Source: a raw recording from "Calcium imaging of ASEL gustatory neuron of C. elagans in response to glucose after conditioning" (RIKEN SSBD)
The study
Adult worms were fed overnight on NaCl-free plates with 100 mM glucose (conditioned) or without glucose (naive). Calcium in the taste neuron ASEL was then imaged while glucose at the nose was stepped down and back up. Groups are naive wild type, conditioned wild type and conditioned unc-13(e51), a mutant defective in synaptic transmission.

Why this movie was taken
It is one recording of the naive wild-type control group. The worm's head is held in a microfluidic device; ASEL expresses the FRET indicator YC2.60. Panels show the same field: CFP (left), YFP (middle), YFP/CFP ratio (right; blue 1.5 or less, lower calcium, to red 3.6 or more, higher calcium; brightness follows total fluorescence). There are 241 frames over about 131 s, 0.4 µm per pixel. Glucose starts at 15 mM, drops to 0 mM at about frame 101 (55 s) and returns to 15 mM at about frame 201 (109 s); these switch times are inferred from the protocol. Images are background-subtracted and smoothed, without motion, bleaching or bleed-through correction. Movement and focus change brightness, and colour at dim edges or in autofluorescent tissue is not a calcium readout.

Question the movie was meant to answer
Does the ratio in ASEL of a naive worm change over the recording, and if so, when relative to the glucose steps?

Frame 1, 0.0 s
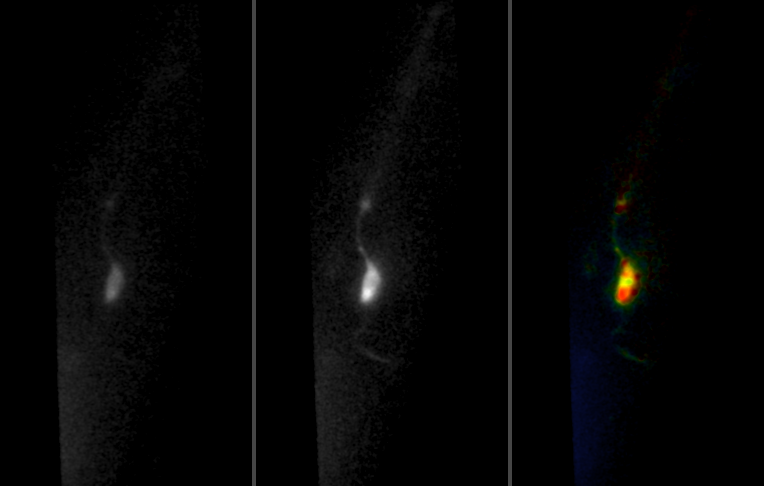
ASEL, the left ASE taste neuron, sits in the head with its cell body behind the nerve ring. It sends a dendrite forward to the amphid opening at the nose, where its ciliated tip samples chemicals, and an axon into the ring, where it drives interneurons. In other work, ASEL is an ON cell: a rise in NaCl activates receptor guanylyl cyclases, cGMP opens TAX-2/TAX-4 channels, and depolarisation lets calcium into the soma. YC2.60 reports that calcium as increased FRET, so YFP rises relative to CFP. The experiment asks whether glucose steps engage this cell in a naive worm, first on removal and then on return. The unc-13 group tests whether conditioned responses depend on synaptic transmission.

The worm is now in 15 mM glucose. The soma is well filled with indicator, and its thin anterior process, probably the dendrite, runs toward the nose through a brighter spot. A short curved process behind the soma may be part of the axon. The soma's ratio averages about 3.3, in the upper part of the scale, and is highest at its posterior end. That patchiness need not reflect calcium, since slight channel misalignment could produce it, and with no earlier frame this level cannot be called resting or activated. It is the starting point for judging later change.

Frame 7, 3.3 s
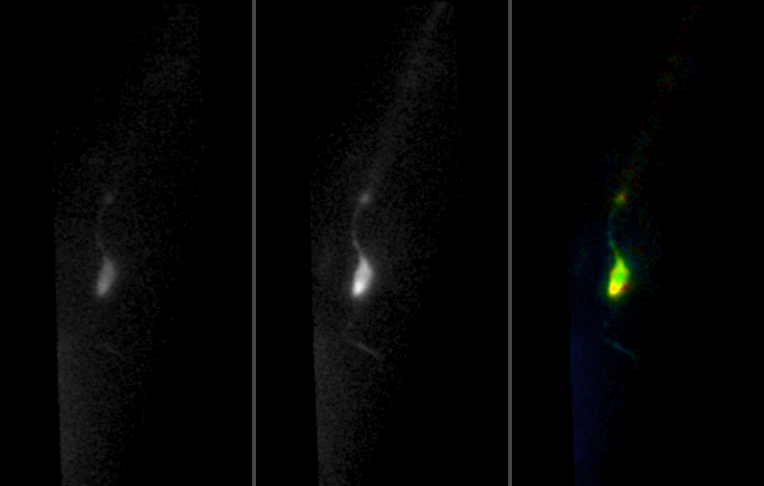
ASEL passes through a brief calcium rise and fall while glucose is still 15 mM, so neither scheduled step explains it. The soma's YFP/CFP ratio climbs from about 3.3 to 3.5 within the first second, stays high until roughly 1.6 s, then falls steadily to about 2.95 by 3.3 s, well below where it began but still above mid-scale. The starting level was therefore already elevated, probably on the way up to this peak, and the fall is not yet over.

The fall spans nearly the whole soma, and the anterior process and its spot drop too, which favours a cell-wide calcium change over the patchy misalignment suspected earlier. The soma also shifts slightly, so movement may contribute.

Probably calcium entry through voltage-gated channels subsided, and pumps cleared the cytosol into the ER and out of the cell; high-affinity YC2.60 may lag behind that clearance. The trigger could be spontaneous activity, input from other neurons, the onset of excitation light or flow settling in the chip. This naive cell's baseline is thus not flat, so later changes must be judged against such fluctuations.

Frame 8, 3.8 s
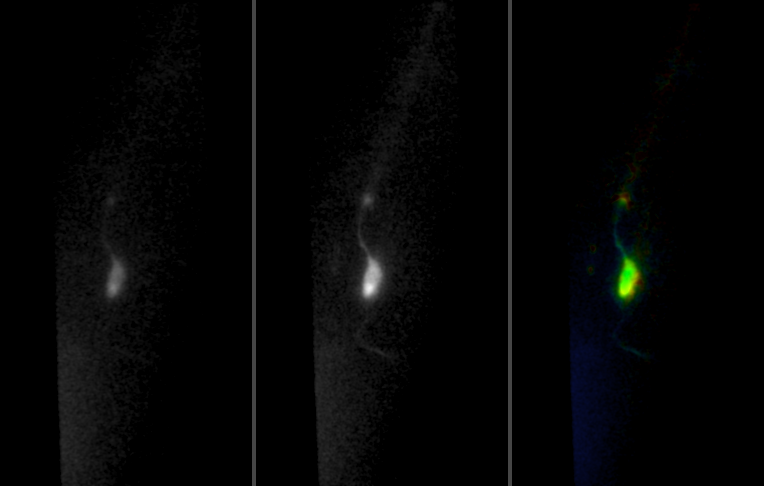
ASEL's calcium is still falling steeply from the early transient, with no sign yet of settling. The soma's ratio drops from about 2.95 to 2.8 in this half-second, roughly the pace of the preceding second, and its anterior and posterior halves fall by the same amount, so the posterior end keeps its modest lead. An equal fall across the cell fits clearance of cytosolic calcium, with pumps working against an entry that has largely shut off. The cell is still above mid-scale, and nothing here marks a baseline.

The worm also moves: the soma and the process behind it shift sideways together, while the spot on the anterior process moves much less, as expected if the head bends or the tissue slides in the channel. The shift could alter focus slightly, but a matched fall in both halves is not what channel misalignment would give; the high ratio along the soma's dim edge is not calcium. The posterior process can now be traced nearly to the soma, supporting its being part of ASEL, probably the axon. Glucose remains at 15 mM.

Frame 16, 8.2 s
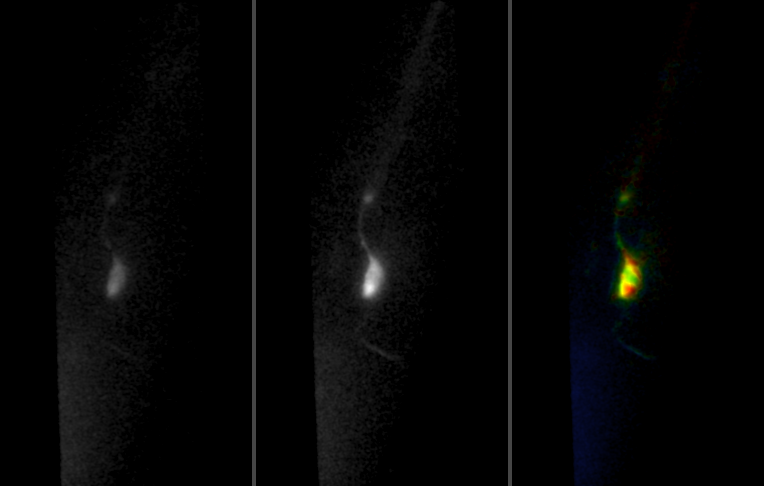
ASEL fires a second calcium rise with glucose still at 15 mM, so its activity is recurring without a scheduled stimulus. The soma's ratio first keeps falling, reaching its lowest level so far, about 2.5, at 5.5 to 6.0 s. It is still low at 6.6 s, then climbs within about a second and is high across much of the soma by 8.2 s, at about 3.1. CFP dims while YFP holds up, as expected from increased FRET rather than a simple focus change, although the patchiness within the soma may still come from movement or misalignment.

A fast rise after a slow decline suggests abrupt calcium entry, probably through voltage-gated channels, then slower clearance. The repeat makes a one-off response to light onset less likely. Intrinsic excitability, synaptic input or uneven flow at the nose remain possible. The spot on the anterior process also rises, but the frames cannot show whether dendrite or soma leads.

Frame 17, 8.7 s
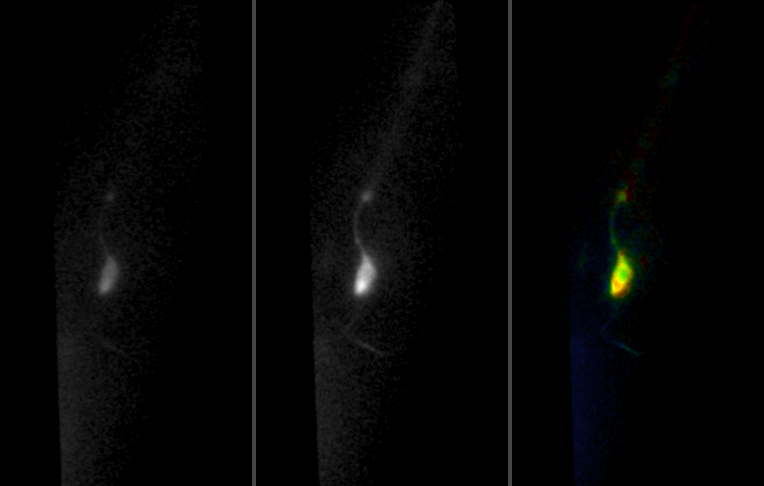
ASEL stays in its second calcium rise, perhaps just past the top. The highest-ratio patches at the soma's anterior edge and posterior end soften, yet most of the cell body remains well above the trough at 5.5 to 6.0 s. If calcium is falling, entry has probably slowed enough for pumps to begin catching up, but half a second is too short to call this the start of decay.

The worm moves again, which weakens that reading. The soma and the process behind it slide sideways together while the spot on the anterior process shifts less, so the stretch between them bows more. The high patches are redistributed as the soma moves, so at least some of the patchiness at 8.2 s was probably motion or misalignment, not local calcium. Muscle contraction bending the head is the likely cause, though whether it is linked to ASEL's activity cannot be told. Glucose is still 15 mM.

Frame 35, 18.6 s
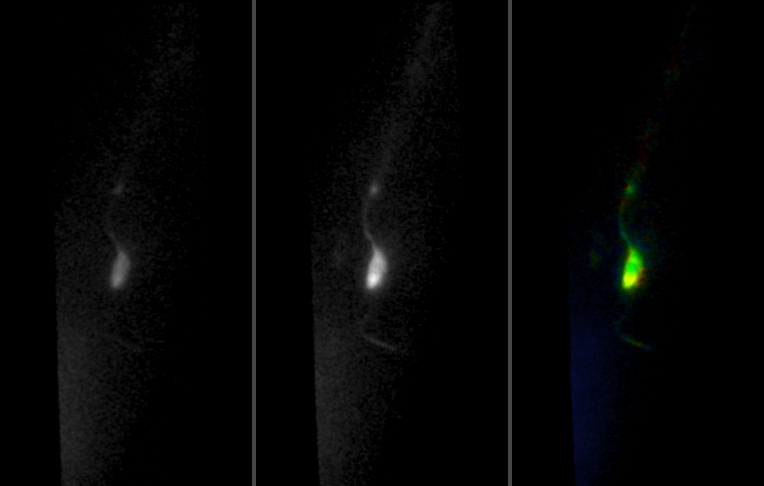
ASEL completes its second calcium transient and begins a third, smaller rise, all in unchanged 15 mM glucose. The soma's ratio is still high at 10.4 s, falls clearly by 12.0 s and reaches a trough of about 2.3 at 14.2 to 14.7 s. This supports the tentative reading at 8.7 s that the cell was just past its peak. The ratio then jumps to about 2.7 within roughly a second, by 15.8 s, and creeps up to about 2.8 at 18.0 to 18.6 s, below the second peak.

The fall and recovery involve most of the soma, so they probably reflect cell-wide calcium. The higher posterior end and the high ratio along the dim edge are less secure because soma, anterior spot and posterior process have shifted together.

The decay over several seconds fits pumps outpacing reduced calcium entry. The recovery starts about as abruptly as the second rise, suggesting renewed entry through the same kind of excitable event, but it stops short. Troughs 8 to 9 s apart hint at a rhythm, but two cannot establish one. Intrinsic excitability and synaptic drive both remain possible. A response to glucose removal must stand out from these swings.

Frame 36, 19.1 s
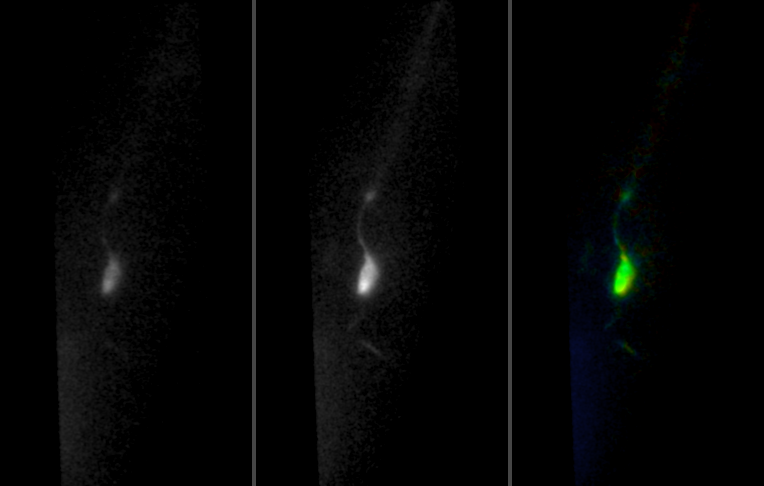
ASEL's third calcium rise pauses or eases slightly, with glucose still at 15 mM. The soma's higher-ratio posterior end drops to match the rest, leaving a more uniform, mid-to-upper ratio, while its main body hardly changes. A real fall would mean clearance is again catching up with entry, but the cell body moves in the same half-second, and the high-ratio fringe along one side shrinks too. Much of the posterior patch at 18.6 s was therefore probably motion misalignment rather than local calcium, and the same caution applies to the higher ratio now at the dendrite's base.

The soma and anterior spot both shift backward, and the soma and posterior process move further sideways, as if the head is retracting and bending. The posterior process now appears as two pieces, one reaching toward the soma and one behind it. Its bend has probably tilted out of focus, which fits a turning axon, although two separate processes cannot be excluded.

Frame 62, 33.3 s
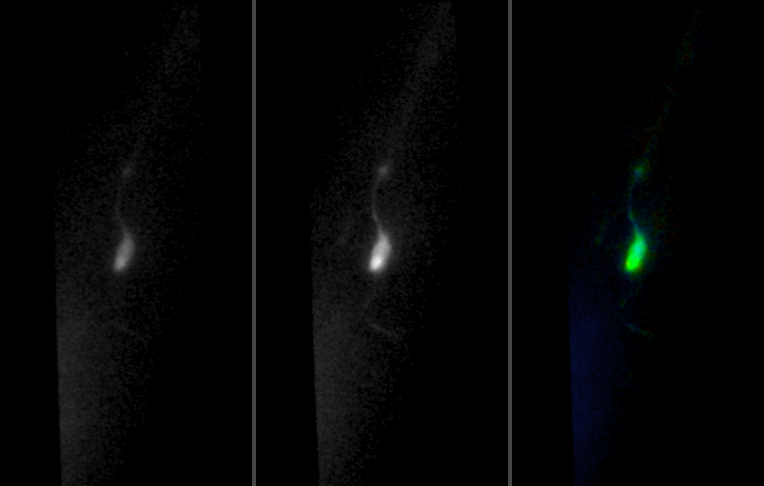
ASEL ends its third calcium rise, falls to a trough, then makes a fourth, smaller rise that is already fading, all before glucose is removed. The soma's ratio slips from 19.1 s, pauses near 23 s and reaches its lowest level so far, about 2.1, at 26.8 to 27.3 s, so the easing at 19.1 s probably did begin a real decline. It recovers slightly by 28.4 s, peaks near 2.7 at about 30.6 s, is still raised at 31.1 s and has partly fallen again by 33.3 s.

The anterior spot and posterior process broadly follow the soma, favouring a cell-wide signal, although the remaining posterior-high gradient may be misalignment as the whole cell slides forward.

Entry probably resumed briefly before clearance won again. This trough comes about 12 to 13 s after the last, against 8 to 9 s before, which weakens the suggested rhythm: irregular intrinsic excitability or fluctuating input fits better. The two posterior pieces now nearly meet at a bend, supporting a single turning axon.

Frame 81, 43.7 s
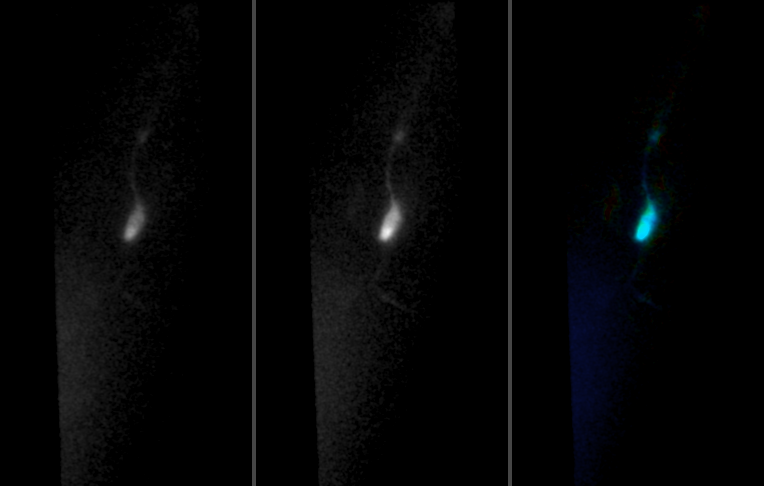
ASEL completes the fall from its fourth rise and ends at its lowest ratio of this interval, still in 15 mM glucose and about 11 s before the scheduled removal. Most of the early drop comes by 36.6 s, as the raised posterior end fades toward the rest of the soma. The ratio then nearly levels off until 42.0 s; a faint upturn at 40.4 s is too small to call a new rise. By 43.7 s the soma has dropped again and become more uniform, with the anterior spot lower too.

The first phase fits pumps clearing calcium after entry subsided, and the plateau suggests that residual entry roughly balanced clearance. The last step probably reflects weaker entry, but is less secure because the whole cell slides forward with the head as it occurs, possibly changing focus or alignment.

The posterior process is traceable around its bend at 40.4 s, further supporting one turning axon. ASEL may thus approach glucose removal from a low level, where a rise would be easier to detect than a fall.

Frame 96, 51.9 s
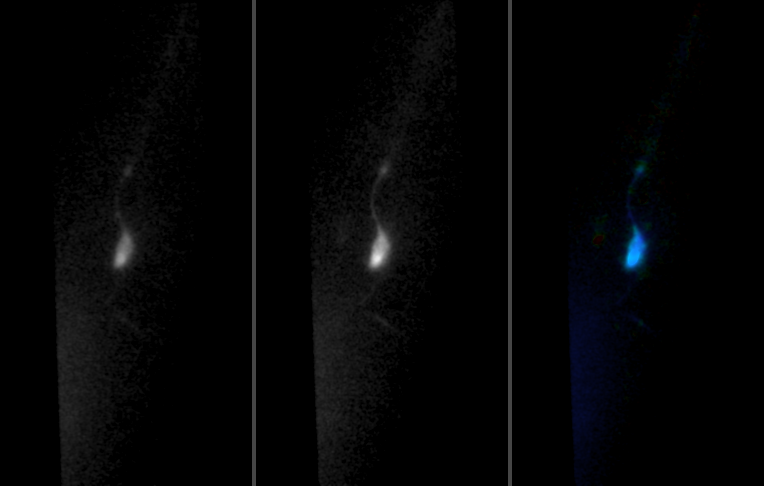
ASEL falls quiet just before glucose removal, settling about 3 s ahead of the step at its lowest ratio since the fourth rise. The soma's posterior end lifts slightly at 44.8 s, but the anterior part does not follow and the cell is moving, so this is not a secure fifth rise. Most of the soma then drops by 46.4 s and more gradually to 49.1 s, after which it stays low and fairly uniform to 51.9 s. The anterior spot also ends lower, favouring a cell-wide fall.

Calcium entry has probably weakened enough for clearance to bring the cytosol near baseline, perhaps because intrinsic activity or synaptic drive has lapsed. Faster bleaching of YFP than CFP could add to the slow decline.

The head retracts, carrying the soma and both processes backward, but the ratio holds while the soma drifts little after 49.1 s, so motion alone is unlikely to explain the low level. Because ASEL was already falling, a low ratio after removal could not by itself be credited to glucose.

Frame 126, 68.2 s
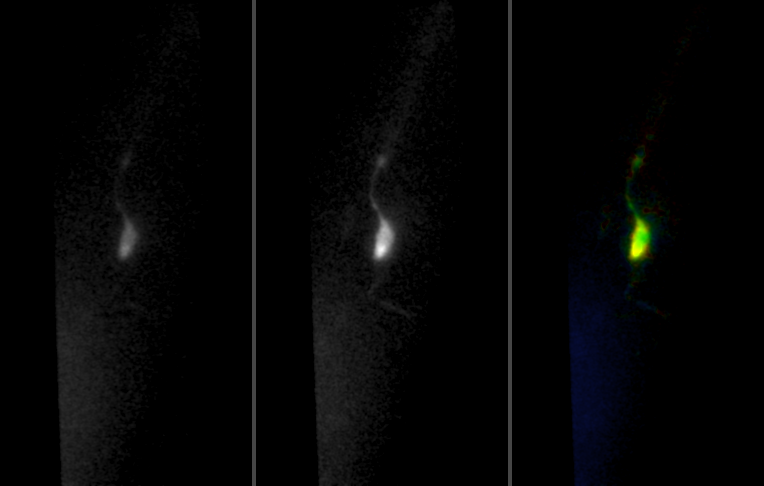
ASEL answers the scheduled glucose removal with its steepest and largest calcium rise so far, an apparent OFF response. The soma is still low, about 1.8, at 54.6 s, begins to climb within half a second of the inferred step and is near the top of the scale by 56.8 to 57.3 s. Its peak, about 3.5, only matches the transient at the start of the recording, but the climb from baseline is much larger than any later swing. CFP dims as YFP brightens, and the dendrite and its spot rise with or slightly before the soma, favouring cell-wide calcium entry over motion.

The ratio stays high to 62.8 s, then falls by 65.5 s and further to 2.9 at 68.2 s, still well above its pre-step level although glucose is presumably absent. Voltage-gated entry probably outlasted the switch before adaptation or weakening drive let clearance win; in other work, L-type EGL-19 channels regenerate ASEL's dendritic depolarisation to NaCl (PMC6401061). The dendrite eases from its peak sooner than the soma, perhaps because thin neurites clear calcium faster, though its dim signal is less reliable.

Three other naive worms in the dataset show the same rise at the same frame, so chance timing is unlikely. Direct sensing, osmotic or flow changes, and synaptic input all remain possible.

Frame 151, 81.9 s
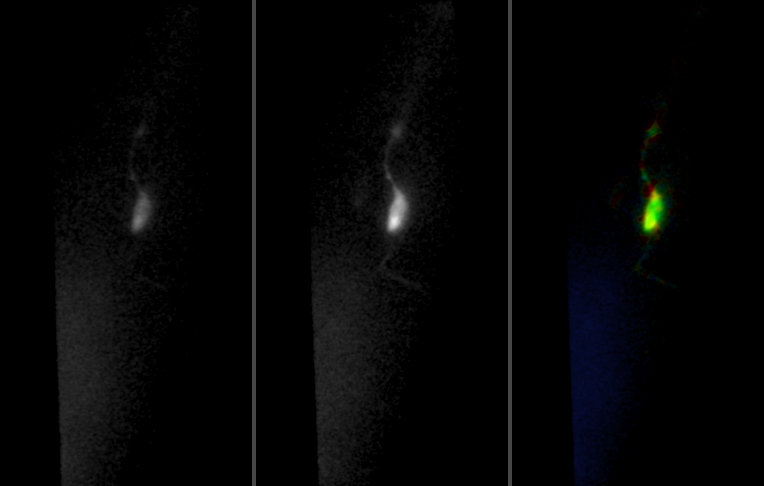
ASEL interrupts its decay with two small further rises in 0 mM glucose, then resumes settling, so the removal response does not end as one smooth fall. The soma's ratio jumps from 2.9 to about 3.2 at 69.3 to 69.9 s, is back at 2.9 by 71.0 s, then rises again to nearly 3.1 from 72.6 to 74.3 s, when the dendrite's base and spot are higher too, favouring renewed calcium entry along the cell. It drops by 75.3 s and then declines more slowly to about 2.8 at 81.9 s, below its level at 68.2 s but still above mid-scale.

No scheduled step coincides with either rise, and the soma hardly moves during them. They may be a late phase of the OFF response, or the fluctuations seen before removal returning on top of it. Voltage-gated entry probably resumed briefly each time before clearance won again. By about 27 s into zero glucose the level has fallen well below the peak, as expected if the drive is transient or adapts.

The head slides forward between 79.7 and 81.9 s, so the high patch at the dendrite's base is probably misalignment. The posterior process is again traceable around its bend.

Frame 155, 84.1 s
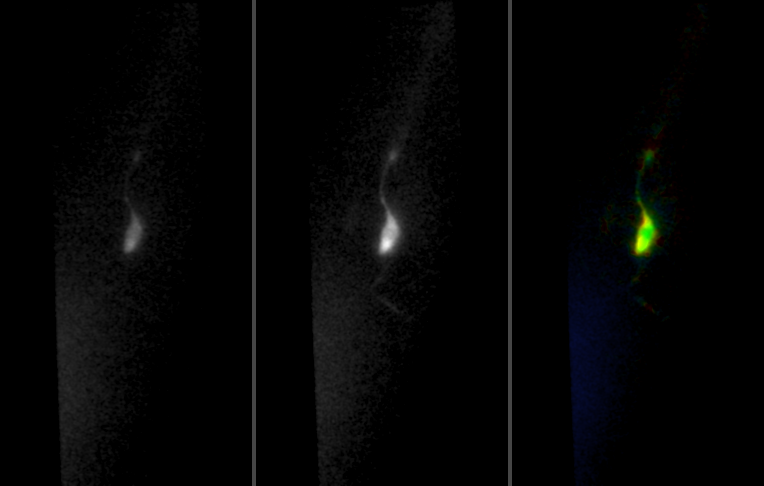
ASEL holds its calcium near the ratio of about 2.8 reached at 81.9 s, a little above mid-scale, so its decay in zero glucose has slowed or paused. The soma's ratio dips slightly at 82.4 to 83.0 s and is marginally higher at 83.5 to 84.1 s, but these shifts are no larger than the flicker expected as the cell moves and do not make a secure new rise. Residual calcium entry probably now roughly balances clearance, about 29 s after the inferred glucose removal.

The head moves forward slightly, then retracts after 83.0 s, carrying the soma, dendritic spot and posterior process backward together. The high patch at the dendrite's base fades by 82.4 s, while most of the soma changes little, supporting the earlier view that it was misalignment. The side-to-side ratio difference within the soma at 84.1 s deserves the same caution. The dendrite straightens as the head retracts, and the axon-like process dims near its bend, probably by tilting out of focus.

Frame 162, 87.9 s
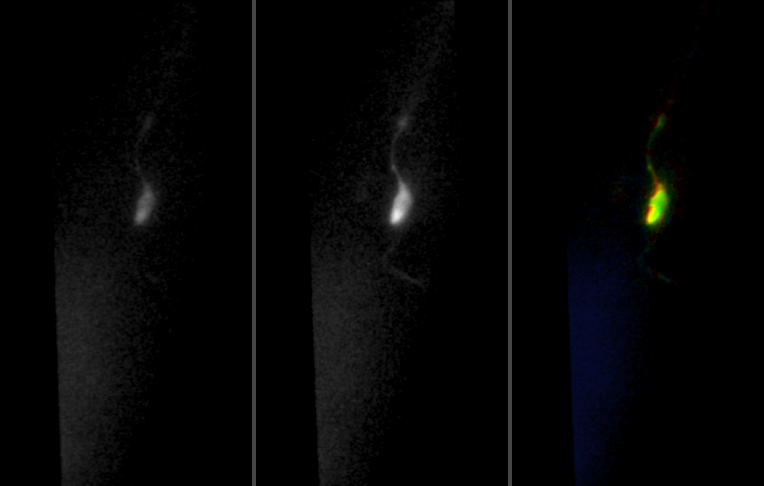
ASEL makes another small, brief calcium rise about 31 to 33 s into zero glucose, so the plateau at 84.1 s was a pause rather than a final baseline. The soma's ratio stays near 2.8 to 85.7 s, edges up at its posterior end by 86.3 s, then jumps across both halves of the cell body to about 3.1 at 86.8 to 87.4 s, with the dendrite higher too. By 87.9 s it has begun to ease, to about 2.95, leaving a high strip along one side.

The jump at 86.8 s comes while the soma has moved little, and the larger forward slide afterwards accompanies the fall, not the rise. An equally fast retraction a few seconds earlier left the ratio unchanged, so movement is an unlikely cause. Renewed entry, probably the irregular activity seen before removal, fits better, although the axon-like process shows no clear matching rise. The side strip and the brief high patch at the dendrite's base are probably misalignment. No glucose step is due until about 109 s, so neither the rise nor its easing can be assigned to a scheduled stimulus.

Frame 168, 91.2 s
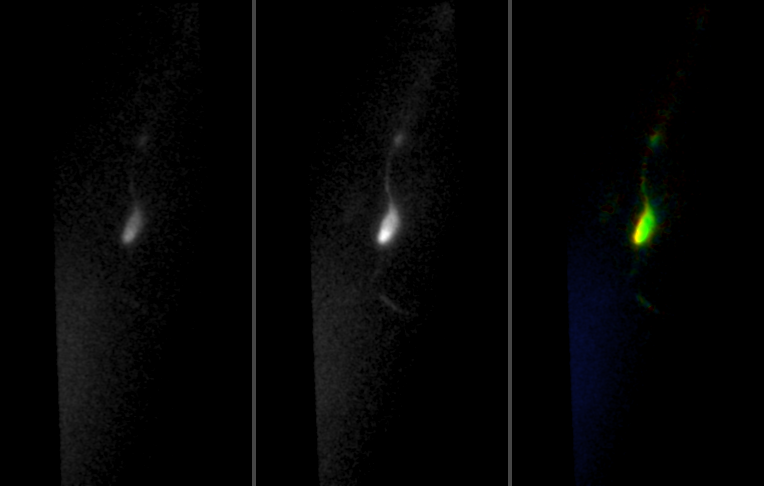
ASEL lets its small late rise fade, and its calcium returns towards the earlier plateau about 36 s into zero glucose. The soma's ratio falls from about 2.95 at 87.9 s to 2.85 at 89.0 s, hovers there to 90.6 s and is about 2.8 again by 91.2 s. Calcium entry was thus brief and weak, and clearance has undone it within about two seconds of its peak. The rise faded to a level no lower than the one it started from, so the cell still carries residual activity well above its quiet state before removal.

The head retracts, mostly around 88.4 to 89.0 s, carrying the soma and both processes backward as the bowed dendrite straightens. The high side strip and patch at the dendrite's base largely disappear as this happens, and a side strip returns by 91.2 s without a matching rise across the soma, supporting misalignment of those edges. The dendritic spot only flickers. Glucose return is still about 18 s away.

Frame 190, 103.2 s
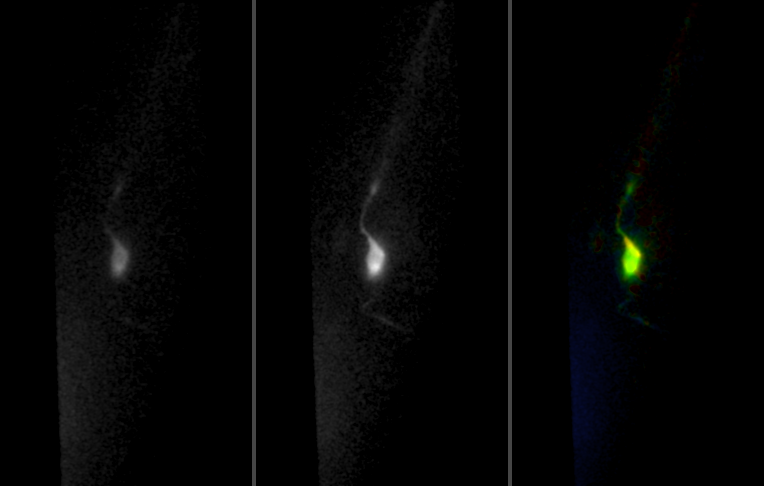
ASEL completes its recovery from glucose removal, then starts a clear new calcium rise in 0 mM glucose, about 7 s before the inferred return. The soma's ratio drops to about 2.6 by 93.3 s, rests near 2.55 to 96.1 s and sinks to 2.3 to 2.4 from 98.3 to 101.6 s, its lowest level since removal, so the plateau at 91.2 s was another pause rather than a baseline. Clearance had probably outpaced a weakened calcium entry, though the cell remains above its level just before removal.

From 102.1 to 103.2 s nearly the whole soma climbs to about 2.9, and the dendrite and its spot rise too, favouring renewed entry along the cell. The head retracts in the same interval and the dendrite bows, so the extra-high anterior edge may be misalignment. The axon-like process shows no clear rise.

The removal response began within half a second of its inferred switch time, so a 7 s timing error is unlikely. This is probably the irregular activity seen before removal, and it means a rise after glucose return could not simply be credited to glucose.

